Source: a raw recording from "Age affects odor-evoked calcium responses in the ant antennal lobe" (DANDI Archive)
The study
The authors image odour-evoked calcium signals in the antennal lobe of living clonal raider ants (Ooceraea biroi) and ask whether odour coding differs between young, nurse-like ants (about two weeks old) and older, forager-like ants (about two months old). Ants received five general odorants, two alarm pheromones or paraffin oil solvent.

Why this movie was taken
It is one of many trials in that collection, not chosen for what it shows. A 20-day-old clonal line B worker (ie1-DsRed, ObirOrco-QF2, 15xQUAS-GCaMP6s) is given 48% isopropanol, a general odorant, triggered from 2.4 to 7.4 s. GCaMP6s reports calcium in Orco-positive olfactory sensory axons in the glomeruli. Right lobe; up is lateral, right is anterior. Top row: mean of 4 planes 25-70 µm deep; bottom: 4 planes 85-130 µm deep. Left: fluorescence; right: dF/F against the first 3 volumes (dark grey none, brighter a rise, black a fall). 40 volumes, 1.21 s apart, 0-47.18 s; 0.385 µm per pixel. Only 8 of 33 planes are used, so some glomeruli are missed. Planes are aligned in x and y only; depth shifts can cause flicker or bright and dark mottling, and bleaching can cause slow dimming.

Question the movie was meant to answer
Does calcium in the antennal lobe change when isopropanol is given, and if so where, when and for how long?

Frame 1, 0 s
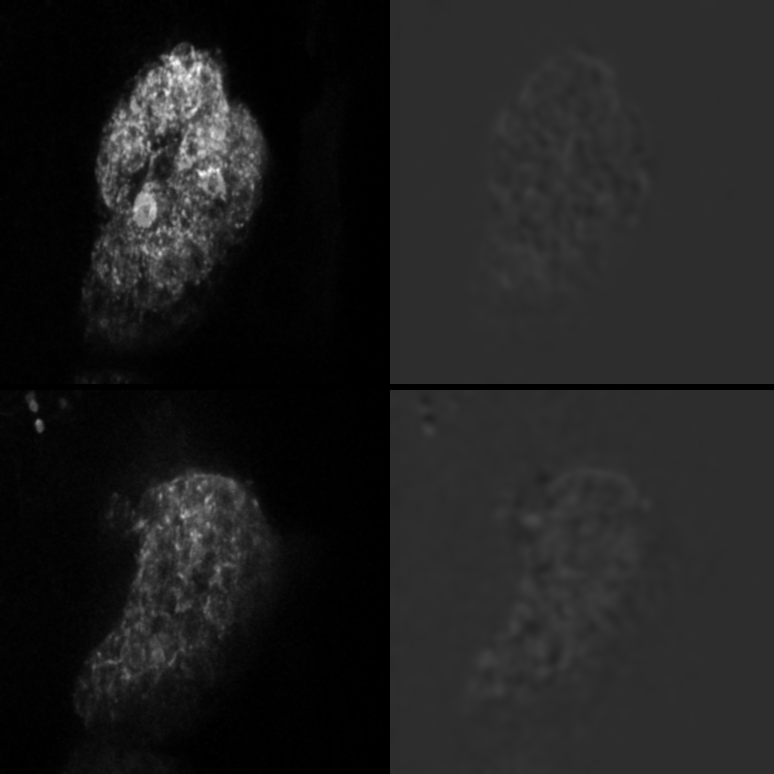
The antennal lobe is the ant's first olfactory relay. Sensory neurons in the antenna bind odorants with receptors built from a tuning subunit and the co-receptor Orco. They send their axons here, where axons thought to share a receptor converge on one glomerulus and excite projection neurons, while local neurons shape the output. Clonal raider ants have roughly 500 glomeruli, so an odour can be coded by which ones respond, how strongly and for how long. When spikes reach the terminals, voltage-gated channels admit calcium and GCaMP6s brightens, so this trial asks which sensory inputs isopropanol recruits, before projection neurons process them.

The lobe is now at rest, over two seconds before the valve is triggered. Resting GCaMP6s fluorescence outlines tightly packed glomeruli around a dim core crossed by a thin labelled strand, probably axons. One oval glomerulus on the posterior side and a smaller one nearer the anterior side stand out, perhaps from denser axons, more indicator or higher resting calcium; brightness alone cannot say which. Deeper glomeruli are dimmer, with brighter rims. The dF/F maps show only faint, fine mottling at both depths, and because this volume belongs to the baseline itself, that is noise or slight movement, with no glomerulus distinctly active.

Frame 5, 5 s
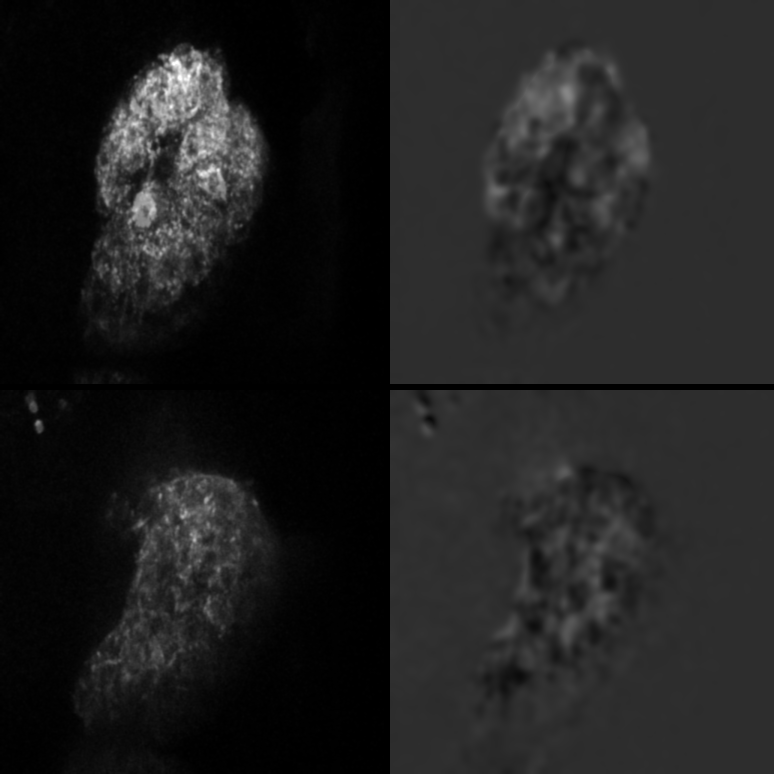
Calcium may be starting to rise in a subset of Orco-positive terminals about 2.4 s after the trigger, but the lobe is also moving, so this is only a candidate response. The lobe stays quiet to 2 s. At 4 s superficial dF/F mostly falls, with a faint rise beside the core. By 5 s a broad lateral group of glomeruli has brightened, with smaller patches along the anterior and posterior edges, while the core and much of the medial lobe are darker. Isopropanol reaching receptors that bind it would depolarise their neurons and admit calcium at only their glomeruli, giving such a patchy pattern.

Movement is a strong alternative: the strand across the core has faded, the bright oval glomerulus has changed outline, and bodies outside the deeper lobe also darken. The deeper glomeruli show mixed rises and falls that look more like a depth shift than a response. A lateral rise that holds its place would favour odour-driven input.

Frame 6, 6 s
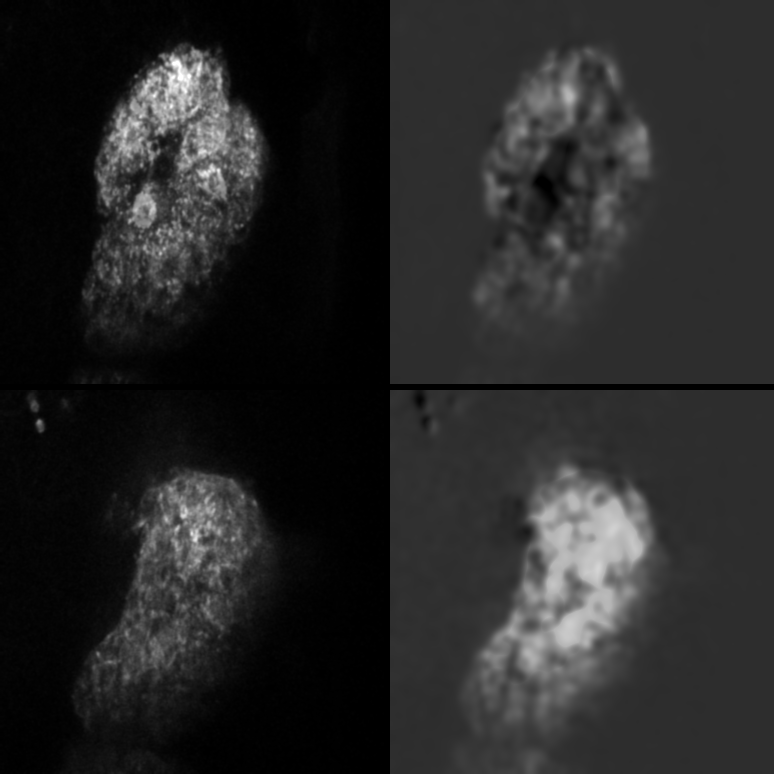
Calcium is probably rising in many deep Orco-positive terminals while isopropanol is still being delivered, about 3.6 s after the trigger, but the lobe's movement could account for part of this. Within one volume the deeper dF/F goes from faint mottling to a strong rise, greatest in the lateral and anterior glomeruli and in a second cluster further medially, with weaker gaps between. In the fluorescence, deep glomeruli look more evenly filled, their bright rims less distinct. A high odour concentration could recruit many receptor types and depolarise their neurons almost together.

A depth shift bringing brighter tissue into these dim planes could also fill in the rims and raise dF/F broadly. The superficial core darkens further and bodies outside the lobe shift slightly, so movement continues. The superficial lateral and anterior-edge rises hold, slightly favouring odour input, but the medial lobe has switched from fall to rise. Whether the deep pattern holds its glomerular positions and fades after the odour will help separate the two.

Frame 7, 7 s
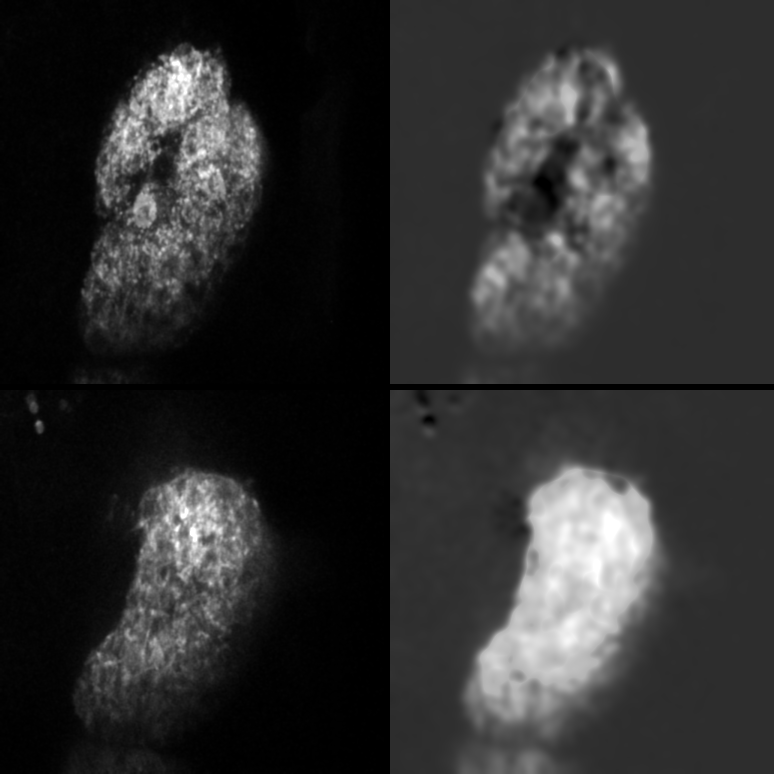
Calcium is probably still climbing in deep Orco-positive terminals as the roughly 5 s of odour delivery ends. The deep rise has spread through nearly the whole lobe and more than doubled since 6 s, from a typical 50% to about 130% above baseline. It fills the earlier gaps, yet the relative pattern is almost unchanged and the lateral-anterior glomeruli still lead. Growth on the same pattern favours odour-driven input: continued spiking would keep admitting calcium, and slow GCaMP6s would sum it. The late-filling gaps could be weaker or slower inputs, or light blurred from active neighbours.

Such a broad rise does not show that every glomerulus is activated. The deep lobe's fluorescence brightens within much the same outline, but a depth shift could add to the rise, and a dim baseline magnifies dF/F. Superficial terminals rise less and more unevenly, most in a lateral group, along the anterior edge and now in a medial-posterior group. The core and the oval glomerulus stay below baseline, probably from movement, although reduced calcium is possible.

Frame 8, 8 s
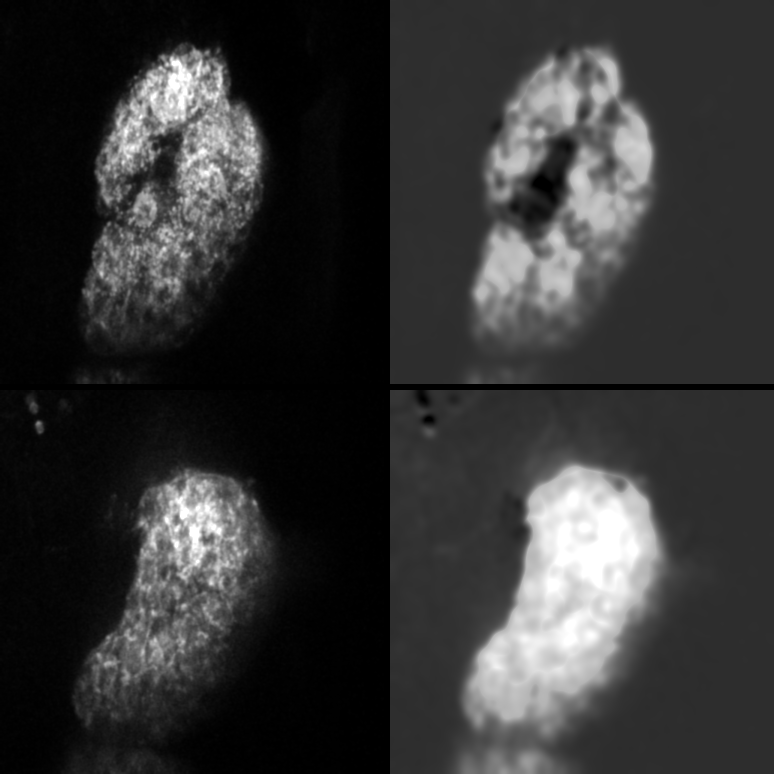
Calcium is still climbing in Orco-positive terminals about 1 s after the valve closed, and the superficial lobe now joins in strongly. Its typical rise nearly doubles, from about 35% to 60% above baseline. The weak, grainy rises of 7 s have merged into strong, sharply bounded patches about the size of a glomerulus or a small group of them: along the anterior edge, beside the core, in the lateral lobe and in two medial clusters. Most grow from sites already raised, and weaker gaps remain between them, as expected if some inputs are recruited more than others. Deep terminals rise even more, to about 180%, still most strongly in the lateral-anterior part. Lingering isopropanol may keep the neurons firing, while slow GCaMP6s lags behind calcium.

The lobe has not stopped moving in depth: the strand across the core has almost vanished and the oval glomerulus looks dimmer and less distinct. Such a shift could sharpen or blur the edges of patches, but it should mix rises with falls. Instead, more than four-fifths of the superficial lobe and nearly all of the deep lobe are up together, so odour-driven input becomes the more likely main cause. The core and oval stay below baseline, and there a depth shift or reduced calcium remains possible.

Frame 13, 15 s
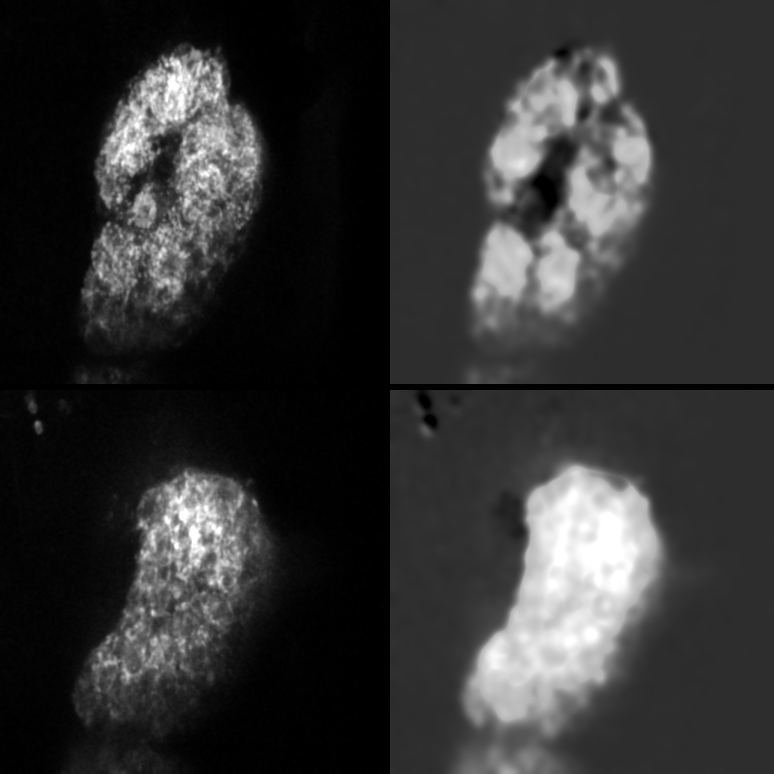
Calcium stays high in many Orco-positive terminals more than 7 s after the valve closed, but the glomeruli now follow different time courses. The deep rise peaks at about 10-11 s, then eases slightly, most clearly in the gaps and medially, while the lateral-anterior part stays strongest. Superficially, a posterior-lateral patch beside the core strengthens by about 11 s and holds, and the two medial clusters become compact and sharply bounded. Meanwhile, the anterior-edge patch shrinks and the weak areas around it fade.

Such divergence at fixed positions, with a stable lobe outline, favours inputs that differ in sensitivity or adaptation over new movement. GCaMP6s usually decays within a few seconds, so the indicator alone probably cannot sustain this plateau. Isopropanol lingering around the antenna, prolonged firing or slow calcium clearance could.

The bodies outside the lobe remain displaced from baseline and the core stays dark, so a lasting depth shift may still inflate the deep rise. The oval glomerulus shows no recruitment.

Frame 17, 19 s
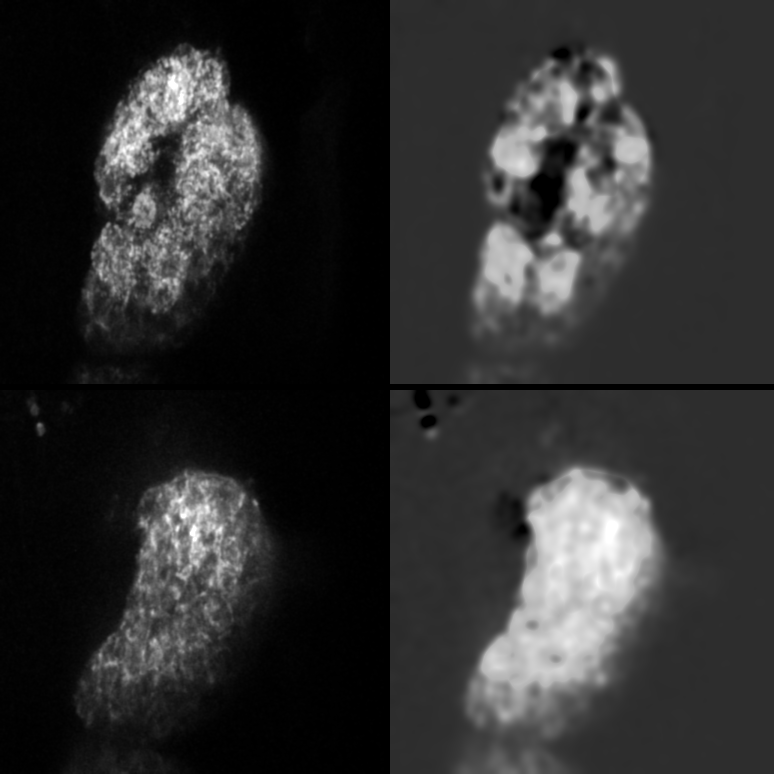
Calcium is now falling in many Orco-positive terminals, about 8 to 12 s after the valve closed, as would be expected if firing wanes and pumps and exchangers clear calcium faster than it enters. The deep rise declines gradually rather than collapsing: its strongest zone shrinks to a narrow lateral-anterior strip, while small gaps open medially. Most deep terminals nevertheless remain well above baseline.

Superficial inputs separate further. Weak areas in the lateral lobe and beside the core break up, and some drop below baseline, whereas the posterior-lateral patch, the compact anterior-edge patch and both medial clusters persist in place. These glomeruli probably receive more sensitive or slower-adapting neurons, still driven by residual isopropanol, although a larger peak would also take longer to fade.

The lobe keeps its outline, but the dark core widens and dark spots outside the deep lobe grow, so slow depth drift or bleaching may contribute to the losses. Falls below baseline therefore need not mean inhibition.

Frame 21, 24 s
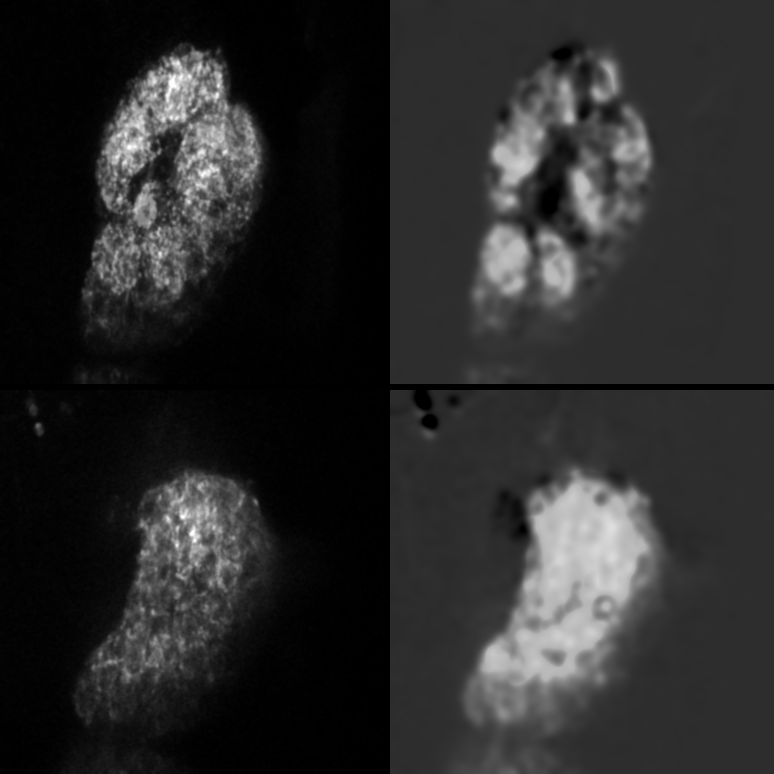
Calcium keeps easing slowly in Orco-positive terminals until 23 s, then the lobe itself moves. Through 23 s the typical deep rise thins from about 120% to 90% above baseline and small gaps open medially, while the superficial patches dim modestly in place, consistent with weakening drive and calcium clearance. Between 23 and 24 s, within one volume, superficial patches in separate regions change shape together: the posterior-lateral patch narrows and breaks up, the anterior-edge patch fades, a small patch between the medial clusters vanishes, and both clusters become rounder.

At that moment the oval glomerulus sharpens and the strand across the core reappears, so the lobe has probably shifted back towards its starting depth. The deficit around the oval also eases, favouring displacement over inhibition as its cause. The shift redraws local patches but lowers the typical superficial signal by only about 3%, so displacement shapes the borders of patches more readily than it could create the broad rise. The medial clusters, posterior-lateral remnant and strip beside the core survive it and are the better candidates for lasting superficial odour-driven input. The deep rise stays broad and keeps its pattern, although the bodies outside that lobe remain dark.

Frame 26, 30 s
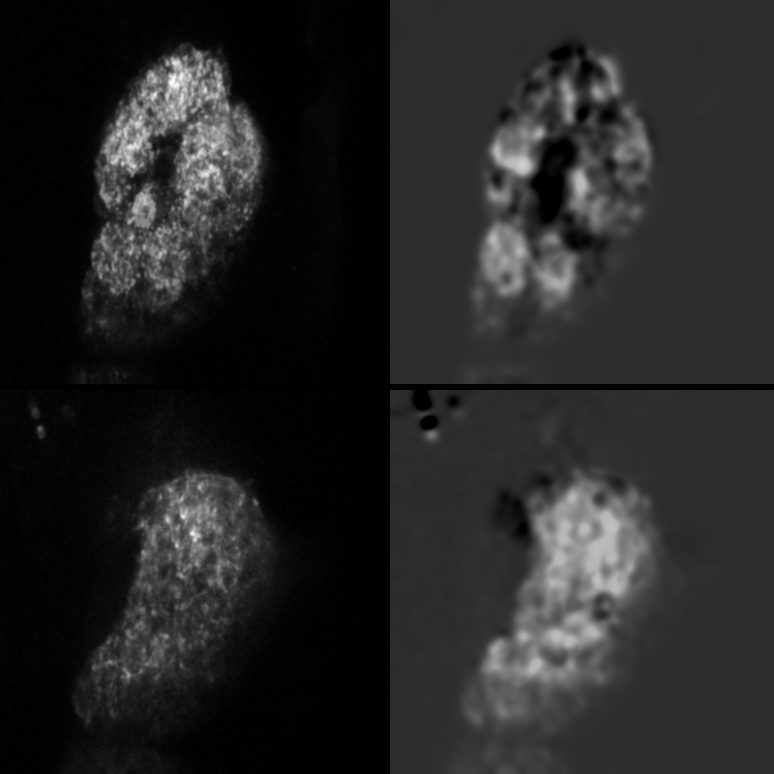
Calcium keeps falling across the deep Orco-positive terminals, about 17 to 23 s after the valve closed, probably because residual isopropanol is clearing and pumps and exchangers are outpacing calcium entry. The typical deep rise roughly halves, from about 80% to 43% above baseline. The loss is no faster than before; the rise now breaks up visibly because the weaker regions approach baseline, first midway along the lobe, leaving a lateral-anterior zone and a band further medially. These regions roughly match those that led at 6 s, as expected if the most strongly driven inputs start first and stay above baseline longest.

The bodies outside the deep lobe stay dark throughout, so the decline is not simply a return to the starting position. That favours odour-driven calcium as the main source of the deep rise, although drift and bleaching could still add to the fall.

Superficially, both medial clusters dim and the strip beside the core shortens, while the posterior-lateral patch shrinks but persists. At about 29 s the dark core widens as its strand fades, which points to renewed slight displacement rather than inhibition.

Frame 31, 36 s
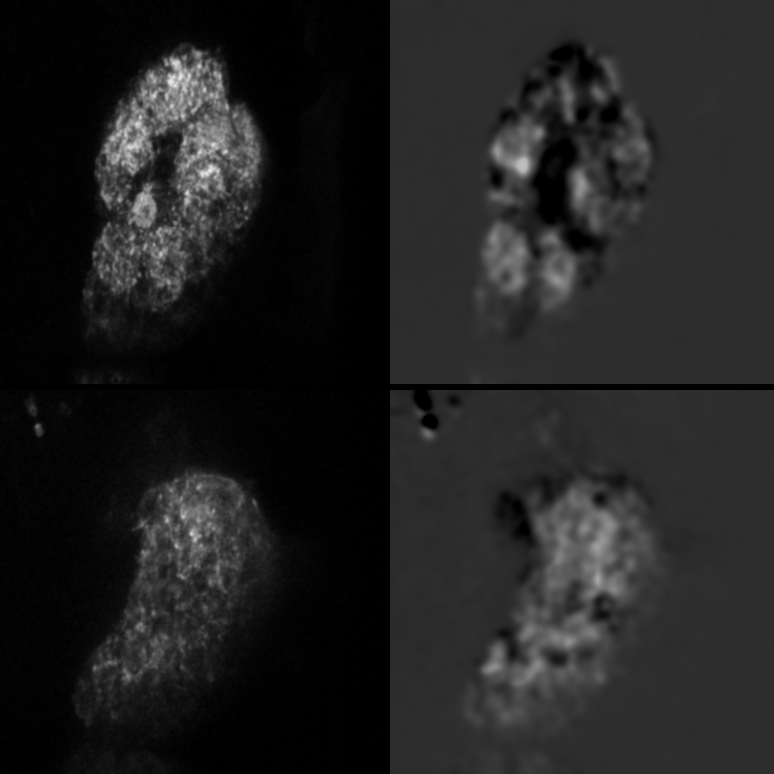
Calcium is returning toward baseline across the deep Orco-positive terminals, about 23 to 29 s after the valve closed. Their dF/F falls in small steps from volume to volume, in strong and weak regions alike, unlike the abrupt displacement at 23-24 s. The lateral-anterior zone dims to a moderate, patchy rise, and the medial band thins and breaks up. This decline is too slow to be GCaMP6s decay alone, so the sensory neurons' drive is probably fading as residual isopropanol clears, while pumps and exchangers remove calcium.

Superficial inputs decline less. Both medial clusters dim in place, and the posterior-lateral patch shrinks toward one small, bright focus, perhaps the terminals of more sensitive or slower-adapting neurons.

Recovery is incomplete. Bodies outside the deep lobe stay dark, the oval glomerulus sharpens slightly and below-baseline spots spread laterally, so slow drift or bleaching probably contributes to the falls; inhibition is not needed.

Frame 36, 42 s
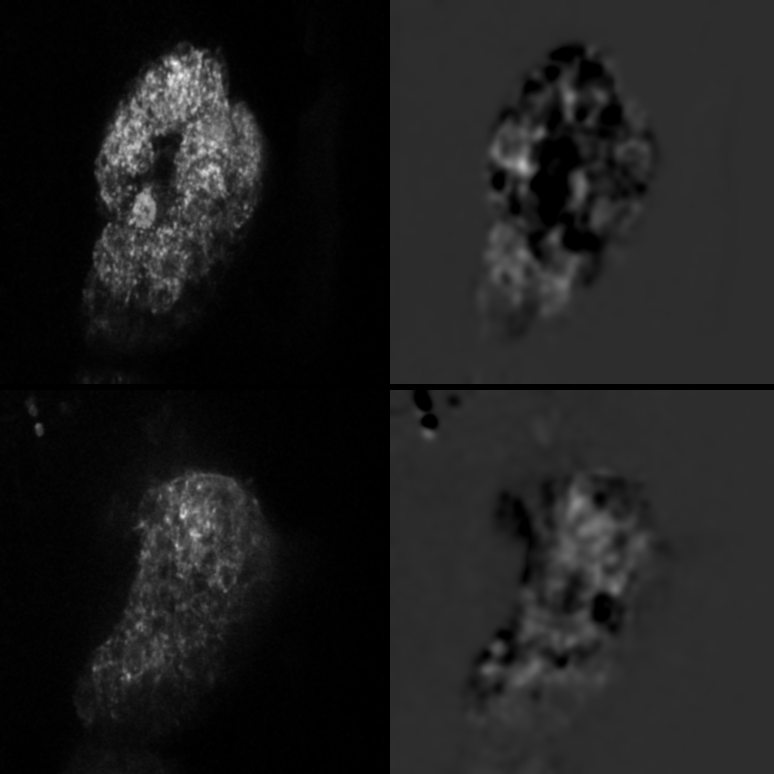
Calcium is nearing baseline in most Orco-positive terminals, about 29 to 35 s after the valve closed, probably because little isopropanol still drives the sensory neurons while pumps and exchangers clear the remainder. The typical deep rise falls from about 20% to 5% by 40 s, then changes little beyond flicker, as expected when recovery slows near rest. A patchy lateral-anterior rise and a faint medial band remain, so the regions that led at 6 s are still among the last to recover.

Superficial inputs now catch up: both medial clusters lose much of their signal and their sharp borders in place. The posterior-lateral focus also dims and changes shape, so it is weaker evidence for one slow-adapting input than I suggested at 36 s.

The superficial lobe shifts slightly back and forth: the strand across the core fades, returns at 41 s and is lost again at 42 s, so some of the change in the focus is probably displacement. The bodies outside the deep lobe stay where they were, so the deep lobe moves less. Below-baseline spots enlarge at both depths, and bleaching or slow drift probably exaggerates the recovery; baseline itself is uncertain.

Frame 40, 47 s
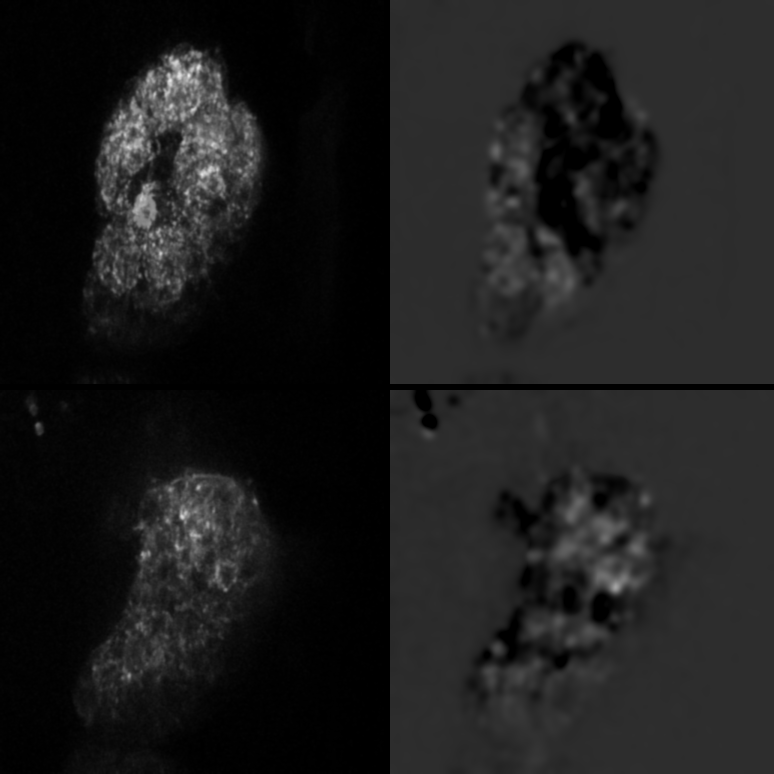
Slow dimming now dominates what changes, 35 to 40 s after the valve closed, while most odour-driven calcium has probably subsided. Superficial terminals in the lateral lobe and along the anterior side fall further below baseline, taking the typical superficial signal from about 7% to 13% under its starting level, and the posterior-lateral focus breaks into weak specks. At 44 s the strand across the core reappears and the oval glomerulus elongates, which calcium alone would not do: the superficial lobe has shifted back and now resembles its starting state more closely than at any time since about 7 s. After that step it holds still while fluorescence keeps falling smoothly, so bleaching explains these deficits better than fresh displacement. A lasting drop in calcium cannot be excluded, but inhibition is not needed.

Both medial clusters keep a weak rise of about 15 to 20% in place. Deep terminals no longer decline uniformly: the lateral-anterior rise becomes patchier, its medial edge sharpens and a small anterior spot brightens, while the gaps beneath darken. Such mixed local changes suggest slight displacement rather than renewed firing.

The typical deep signal is back near baseline although the bodies outside that lobe stay dark, so whatever displaced them does not by itself produce a broad deep rise. Overall, the movie supports a broad, slow, probably isopropanol-driven rise, but its exact extent and full recovery remain uncertain without a solvent trial.

